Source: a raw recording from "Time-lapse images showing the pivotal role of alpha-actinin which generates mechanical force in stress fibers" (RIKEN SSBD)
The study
The authors use mouse C2C12 myoblasts expressing either an shRNA against all four isoforms of the actin crosslinker alpha-actinin or a non-targeting shRNA. They record confocal time-lapse of stress fibers, FRAP of GFP-actin on a stress fiber, and phase-contrast movies of migrating cells.

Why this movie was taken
It is one of several confocal recordings of knockdown and control cells, apparently made for comparison. This is a knockdown cell; "KO" in the file name does not mean knockout. The live cell is on a fibronectin-coated dish, 3-8 h after seeding, at 37 C and 5% CO2. Green is myosin IIA-GFP; magenta is LifeAct-mCherry (filamentous actin, including stress fibers); overlap looks white. Single panel, one confocal plane, so anything out of that plane is missed. 21 frames, 30 s apart, 0 to 10 min; 0.142 µm per pixel, field 136 µm wide. No stimulus or drug is recorded. Each channel has its own fixed contrast, so colour balance does not give relative protein amounts. There is no drift or bleaching correction; gradual dimming or a colour shift is probably photobleaching.
Question the movie was meant to answer (inferred; not stated in the record): how are myosin IIA and actin filaments arranged in a cell with reduced alpha-actinin, and do they move or change over 10 min?

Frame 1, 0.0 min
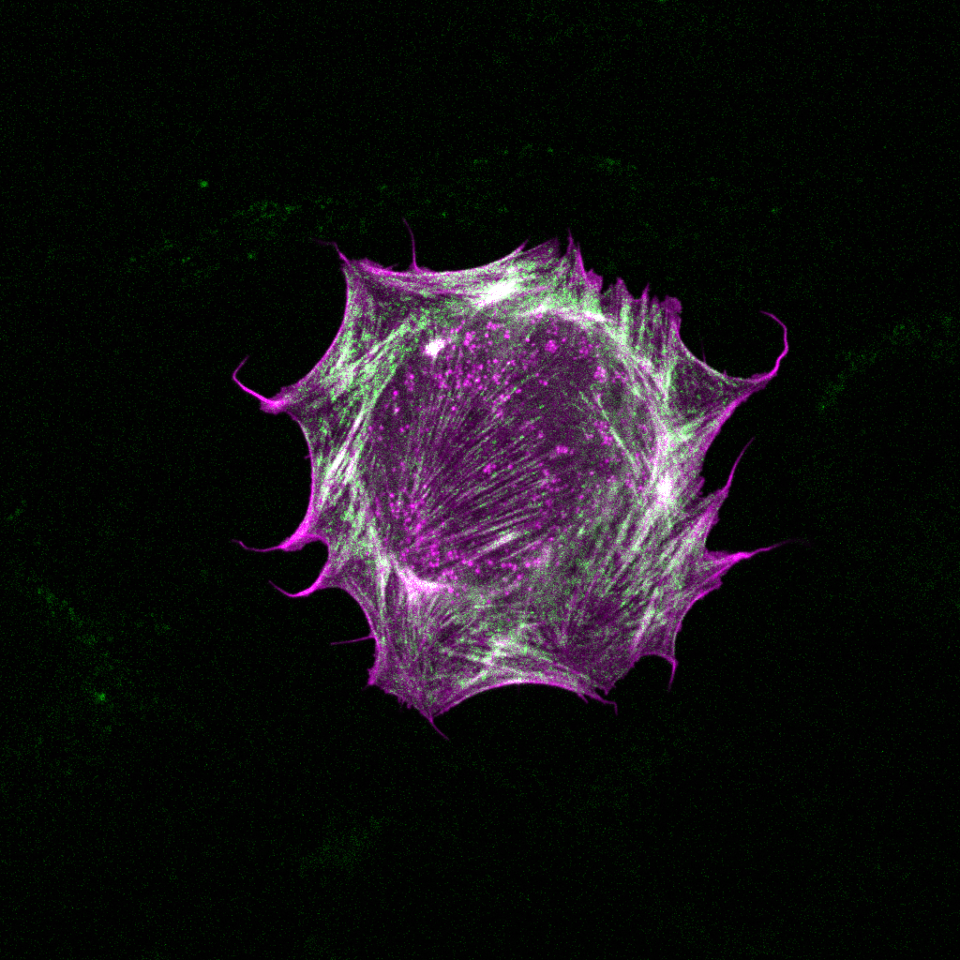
This myoblast, spreading on fibronectin, carries a contractile actin network built from three main parts: actin filaments, bipolar myosin IIA filaments that pull on them, and crosslinkers that hold the bundles together. In ordinary stress fibers, alpha-actinin and myosin II alternate along the bundle, and focal adhesions pass its tension to the substrate. Here all four alpha-actinin isoforms are targeted by shRNA, so the movie probes how actomyosin is arranged, and whether it stays put, when that crosslinker is scarce; how much remains cannot be read from the frame.

The cell probably already generates tension: its edge bows inward between pointed corners, as expected when a contractile cortex pulls between anchored sites. Myosin IIA concentrates with actin in a broad ring of bundles and patches around the cell, with a few dense clumps that may be locally gathered actomyosin. The thin processes at the corners contain LifeAct but little visible myosin; they are probably retraction fibers or filopodia. Inside the ring, finer fibers fan out from a zone at one side and carry sparse, punctate myosin among actin-rich dots of unknown identity, possibly endocytic or adhesive structures. So bundles and myosin recruitment persist despite the knockdown; whether they are stable, flow or contract needs later frames.

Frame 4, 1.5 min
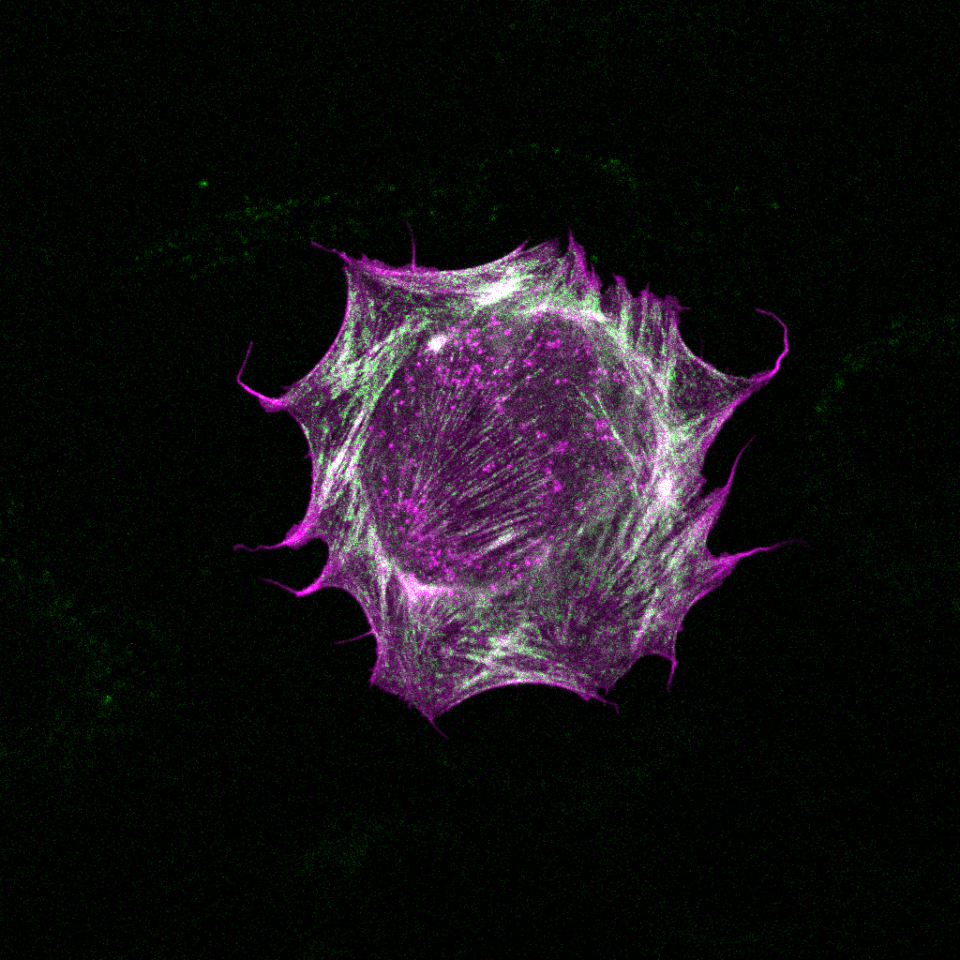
Most of the contractile network holds its shape over these 90 s, so myosin pull is probably balanced by adhesion to fibronectin and resistance within the network. The inward-bowed edges, the outer ring bundles and the fine central fibers keep their positions. The ring's inner border is the exception: on one side its actin and myosin IIA have moved about half a micrometer outward, and the dense clump at the inner border has moved a similar distance toward the cell edge. Because the movement is outward, it is not inward flow; peripheral actomyosin pulling its inner margin toward the anchored corners would fit. Elsewhere enough connection remains to hold the bundles despite the knockdown, perhaps through residual alpha-actinin, other crosslinkers or myosin itself. Molecules could still be exchanging within bundles that look fixed.

The actin-rich dots are much more dynamic: between the stationary fibers, many shift, appear or vanish from one 30 s frame to the next. That favors short-lived actin assemblies or moving vesicles over stable adhesions, though dots may also leave the confocal plane.

Several thin processes on one side swing or straighten while their bases stay fixed, so their tips are probably not firmly attached; these are more likely filopodia or released retraction fibers than taut, anchored ones.

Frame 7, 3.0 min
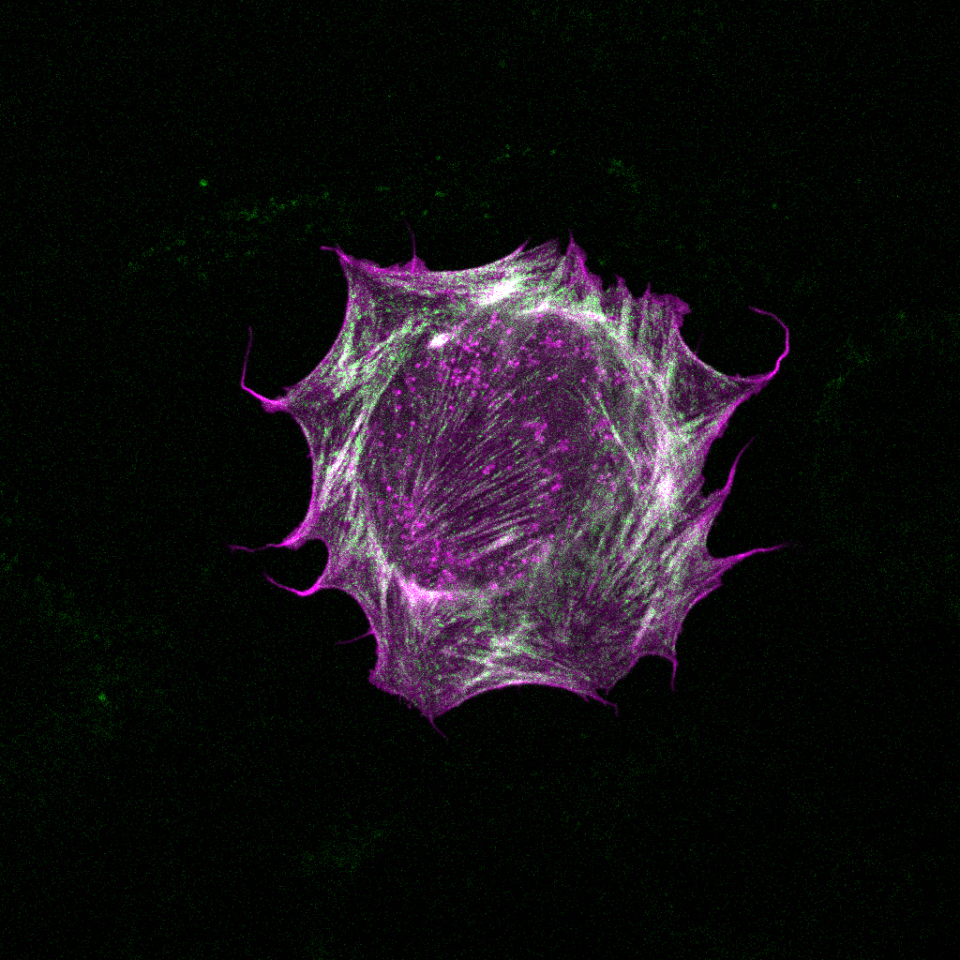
The cell keeps its outer scaffold anchored while the inner margin of its actomyosin ring gives way outward. The outer bundles, the fine central fibers with their punctate myosin IIA and the concave edges hold their places. On one side, however, the ring's inner border has now shifted 1-2 µm toward the cell edge, and it begins to draw out into a smooth arc. The myosin-rich clump at the inner border has traveled about 1.1 µm since the start and looks narrower. Local contraction between this margin and the anchored corners would explain both, though a change in cell height under a single confocal plane could add to the shift.

Actin assembly goes on beside this scaffold. At one corner, the spiky edge broadens into a small rounded lobe with LifeAct but little visible myosin, probably a local protrusion driven by branched actin polymerization. Between the central fibers, actin-rich dots build up into a small cluster from 2.0 to 3.0 min, while others nearby rearrange. Their lack of obvious myosin and their rapid turnover fit endocytic or endosomal actin, though small podosome-like assemblies remain possible.

One process at the opposite corner shortens slightly, which could be retraction or bending out of the confocal plane.

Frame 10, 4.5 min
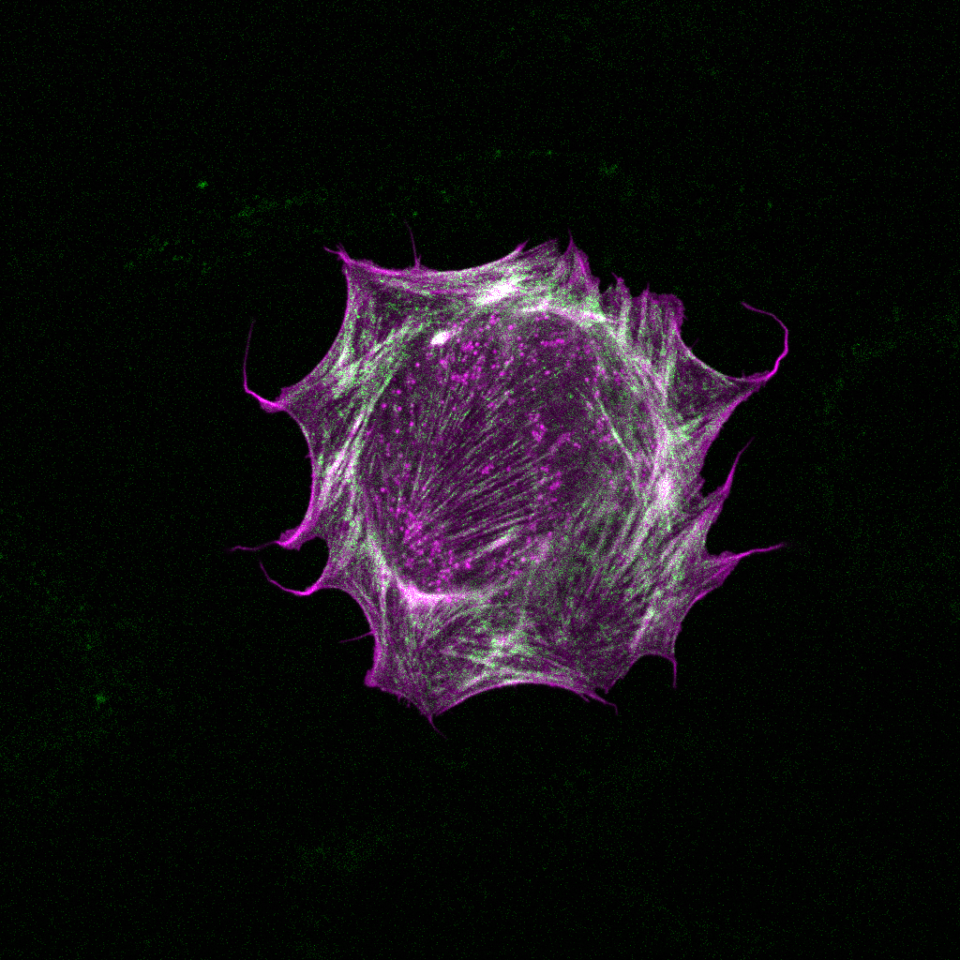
The ring's inner margin keeps creeping outward against an outer scaffold that does not move. On the same side as before, its actin-myosin border has gone 1.5-2.5 µm toward the edge since the start and now forms a thin, continuous arc. The inner-border clump has advanced to about 1.6 µm from its starting place without becoming clearly more compact. The outer bundles, the concave edges and the fine central fibers keep their positions, so the rearrangement is local and does not shorten the cell.

The actin-rich dots keep reorganizing among the fixed fibers, but not all at one rate. Individual dots near the clump shift or vanish between frames, while the small cluster among the central fibers changes outline yet remains recognizable throughout. Some groups therefore outlast single dots, perhaps because actin assembles repeatedly at the same site or because vesicles gather there.

At the edge, the rounded corner lobe stops advancing and may draw back slightly, so its actin assembly is probably now roughly matched by retrograde flow or membrane tension. Thin processes on both sides bend a little at their free ends while their bases stay anchored.

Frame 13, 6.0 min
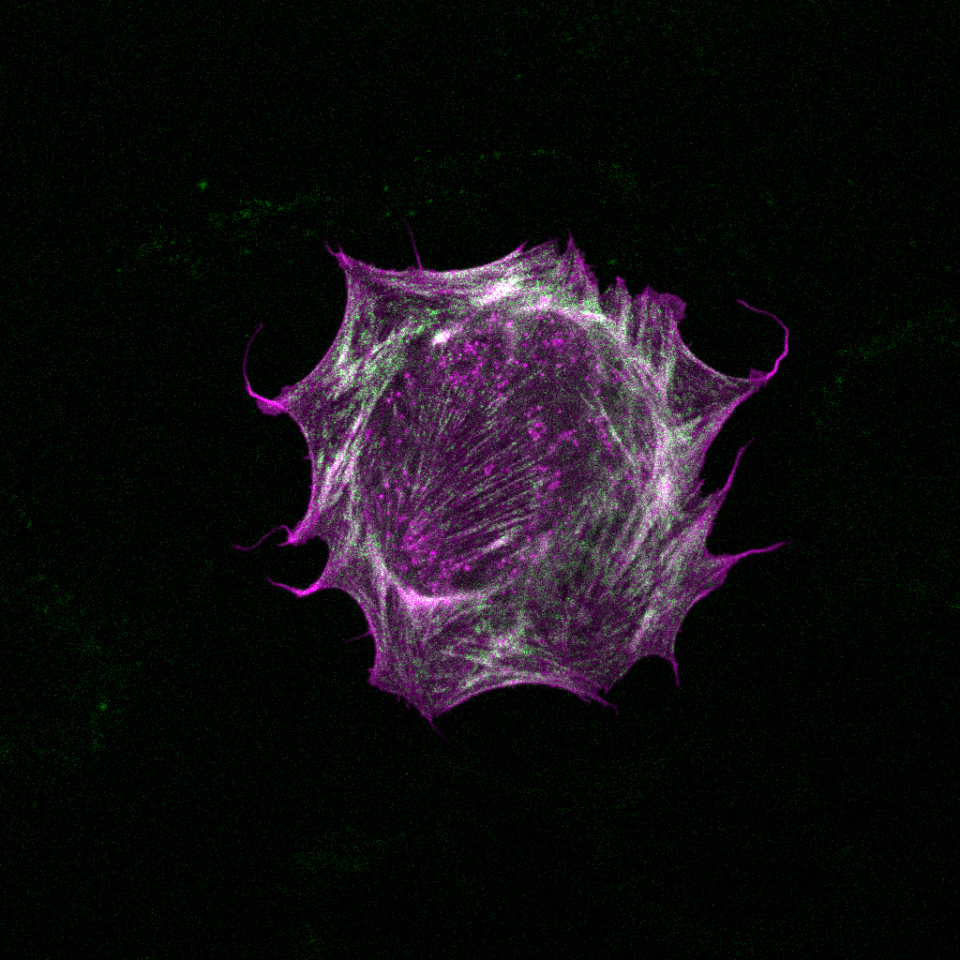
The outer contractile scaffold still does not yield, while the ring's inner margin goes on moving outward more slowly. The outer bundles, concave edges and fine central fibers keep their places through 6 min, so their anchorage continues to match myosin IIA pull. The inner border on one side is now about 2-2.5 µm nearer the cell edge than at the start, drawn into a smooth arc, and the inner-border clump has traveled about 1.8 µm. A bundle tightening between anchored sites would straighten in this way, but neither its tension nor its height is measured. Myosin IIA-GFP looks fainter in parts of the ring, but photobleaching could explain that, so I would not read it as myosin leaving the bundles.

The long-lived actin cluster among the central fibers now reads as a small, uneven ring around a dimmer core, roughly 2-3 µm across. It lacks obvious myosin. Actin assembling around a large vesicle, such as a macropinosome, would fit, as would a small podosome rosette; without a membrane or adhesion marker, neither can be chosen. Nearby single dots continue to rearrange within 30 s.

At the edge, the curved process on one side straightens and its tip draws closer to the cell, while its neighbor develops a bend near its base. Such slack fits processes carrying little tension, unlike the smoothly concave edges between them.

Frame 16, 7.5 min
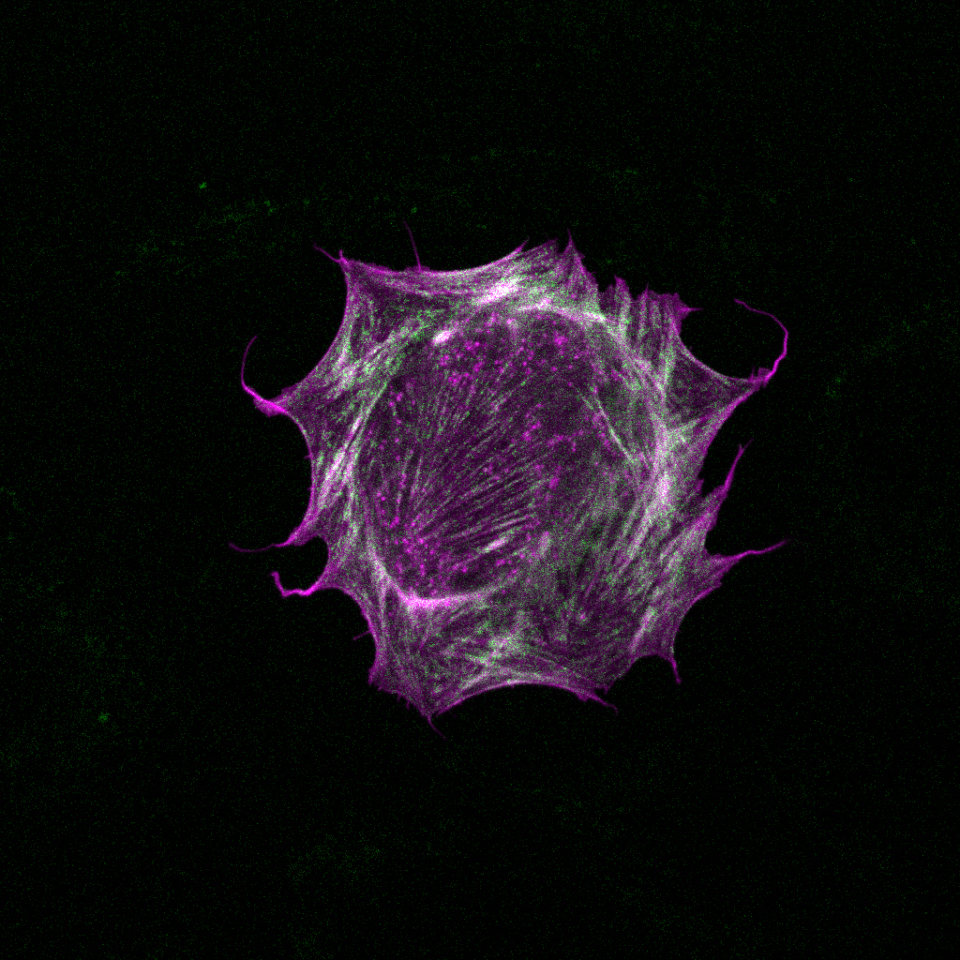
The cell takes apart some of its small actin assemblies while the outer contractile scaffold stays put. The ring of actin among the central fibers loses its outline by 6.5 min and is only scattered dots by 7.0-7.5 min, while the myosin-bearing fibers around it keep their places. The cluster lasted several minutes, then its ring form broke up quickly, which fits actin shed from an internalized vesicle or a dissolving podosome rosette; drift out of the confocal plane is also possible. Either way, it was not a lasting part of the contractile network. The inner-border arc creeps only slightly farther outward and the nearby clump barely moves, so that rearrangement is slowing. On the other side of the ring, the network between oblique bundles thins into small dark gaps, which could be local pulling apart or a change in height.

At the edge, the corner lobe pushes out further by 7.0 min. Within the next 30 s its shoulders draw back slightly and a thin LifeAct-rich spike, 1.5-2 µm long, projects about 1 µm past the former margin. Broad actin assembly has probably given way to growth of a filament bundle, as in a filopodium. On the opposite side, one process curls its tip into a hook while its neighbor straightens, again with fixed bases. The concave edges between corners do not deepen.

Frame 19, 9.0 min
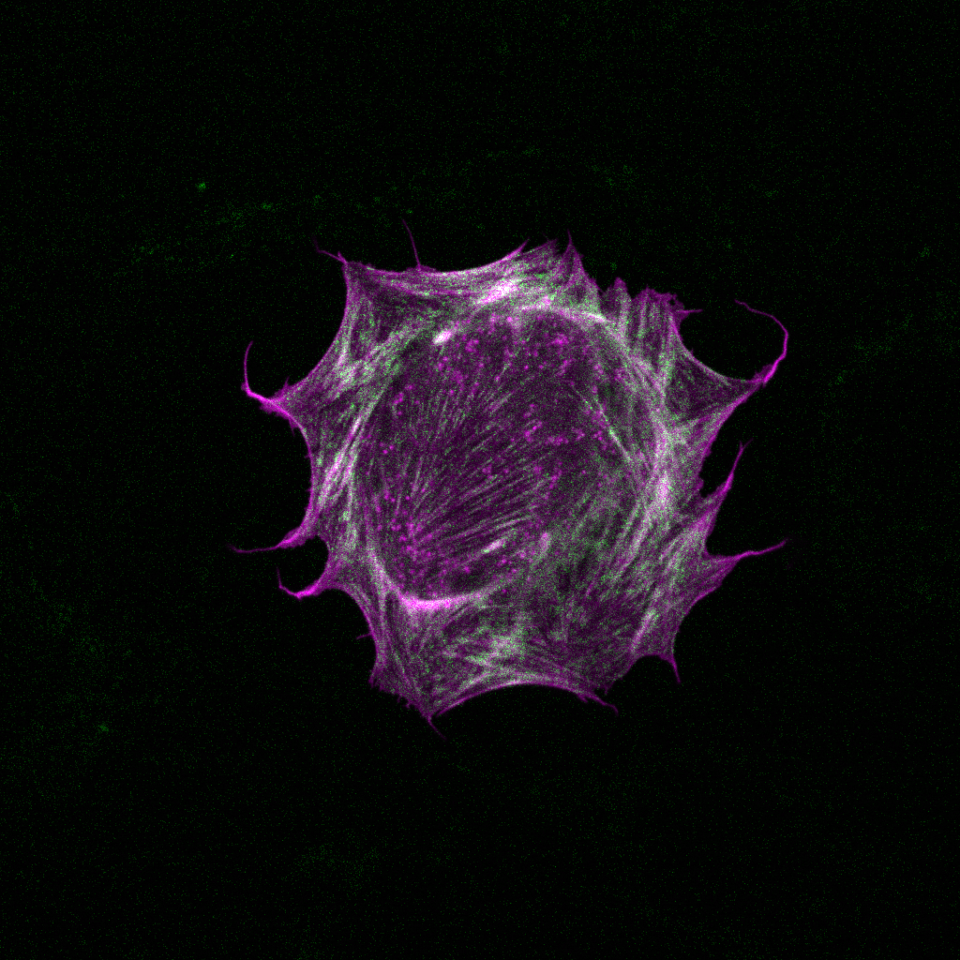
The cell keeps its contractile scaffold nearly in place in this interval while actin turns over around it. The outer bundles, fine central fibers and concave edges hold their positions, and the inner-border arc and clump, which had been moving outward, have almost stopped. A mobile margin that slows against a fixed periphery fits local tension coming into balance, although tension is not measured. On the other side of the ring, the dark gaps between oblique bundles persist and deepen, so the network there has not settled. Such bundles can persist despite the knockdown, but this does not show that they are as stiff or as tense as control bundles.

Among the central fibers, actin-rich dots gather by 8.0 min into a short, irregular chain that is still recognizable at 9.0 min, though its individual dots shift. Like the earlier ring, it carries no obvious myosin; repeated actin assembly on clustered vesicles would fit, but its identity remains open.

At the edge, the hooked process opens and its tip thins between 8.0 and 9.0 min while its base stays fixed. Its free end is probably unattached and bends passively, though part of the tip may have left the confocal plane.

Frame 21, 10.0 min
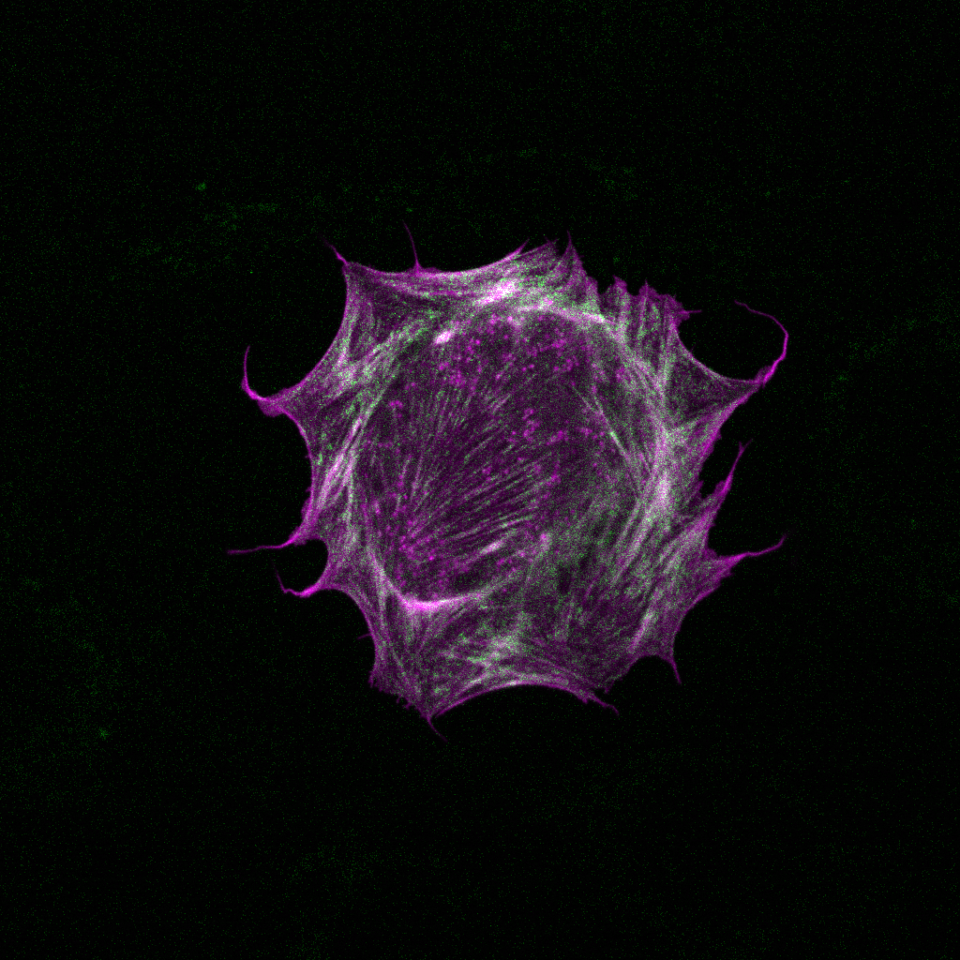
The outer contractile scaffold ends the 10 min much as it began, with outer bundles, central fibers and concave edges in place and no rupture. The inner margin does not: on one side it finishes 2-3.5 µm nearer the cell edge, as a smooth arc, and the inner-border clump finishes about 2 µm from its start, with little movement in this last minute. Most myosin IIA and actin can therefore stay anchored on this timescale despite the knockdown, while parts of the network still rearrange. Other work reports that depleting all alpha-actinin isoforms speeds myosin and actin flow along stress fibers (PMC11347286); here the myosin puncta on the central fibers show no steady drift along them, though a slow or brief flow could be missed at 30 s intervals. Fixed position does not rule out rapid exchange of molecules within bundles or weaker tension.

Small actin assemblies keep turning over. LifeAct-rich dots beside the inner-border clump change places without becoming more numerous, and the chain among the central fibers persists in altered form. The dots carry no obvious myosin, so repeated local actin polymerization, perhaps on vesicles, is more likely than breakage of contractile bundles.

At one corner, a thin process swings outward and straightens from a fixed base, again suggesting an unattached tip.

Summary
Myosin IIA filaments pull on actin bundles held together by crosslinkers, and adhesions to fibronectin resist the pull. In this alpha-actinin knockdown myoblast, a myosin-rich ring surrounds a central field of finer fibers with punctate myosin. The concave outer edges, outer bundles and central fibers barely move from 0.0 to 10.0 min, so pull and anchorage are probably balanced there.

The ring's inner margin is mobile. On one side it shifts 2-3.5 µm outward and smooths into an arc, about three quarters of it by 6.0 min. The dense inner-border clump shifts about 2 µm toward the edge, most of it by 6.0 min. On another side, dark gaps open between oblique bundles after about 6 min.

Small actin assemblies change faster. A corner lobe broadens by 3.0 min, pushes out further at 7.0 min, and by 7.5 min carries a thin spike. An actin ring without obvious myosin is clear at 6.0 min, has lost its outline by 6.5 min and is scattered dots by 7.5 min. Dots turn over throughout without becoming more numerous, while several processes bend from fixed bases. Overall dimming is probably photobleaching.

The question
The movie answers partly. Myosin IIA overlaps actin in the peripheral ring and dense clumps, appears as puncta along the central fibers, and is scarce in processes and actin dots (0.0 min). Most bundles and the outer edge hold position (0.0 versus 10.0 min), but part of the inner border moves outward (0.0, 3.0 and 6.0 min), and actin dots rearrange throughout. Large-scale collapse or rupture is not seen.

Other work reports faster flow of myosin and actin along stress fibers when all alpha-actinin isoforms are depleted (PMC11347286). In this cell, apparent motion along bundles is about 0.02 µm/min, no faster than in two control cells from the same dataset, though slow or brief flow could be missed. One control also has concave edges, thin processes and a fan of central fibers, so these are not specific to the knockdown. With so few cells, no difference can be attributed to alpha-actinin loss. Residual alpha-actinin, tension and molecular exchange are not measured, and myosin spacing along bundles was not quantified.

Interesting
1. The ring's inner border moves outward while the nearby outer edge stays put. Peripheral actomyosin may be compacting, or the thin central zone expanding. I am fairly sure of the shift, unsure of the cause; image sharpness stays steady, so gross focal drift is unlikely, but a local height change is possible. Z-stacks with flow tracking, with and without blebbistatin, in knockdown and control cells would test it.

2. Actin without obvious myosin forms a ring 2-3 µm across, which loses its outline within 30 s. It could coat a macropinosome or be a podosome rosette. Similar dots crowd the center of a second knockdown cell but are sparse in the two controls, too few cells to draw a conclusion. Fluorescent dextran uptake plus a membrane marker, cortactin and vinculin would distinguish these, and Arp2/3 inhibition would test for branched actin.

3. The central fibers fan out from a zone near the ring where actin dots gather. They resemble thin cortical stress fibers, which in other cells form mostly beneath the nucleus and end in small focal adhesions (PMC7877910), but may instead share a nucleation site. The geometry is fairly clear, its meaning a guess. Paxillin imaging, a nuclear marker, TIRF and laser cutting of single fibers would show whether they are anchored there and under tension.

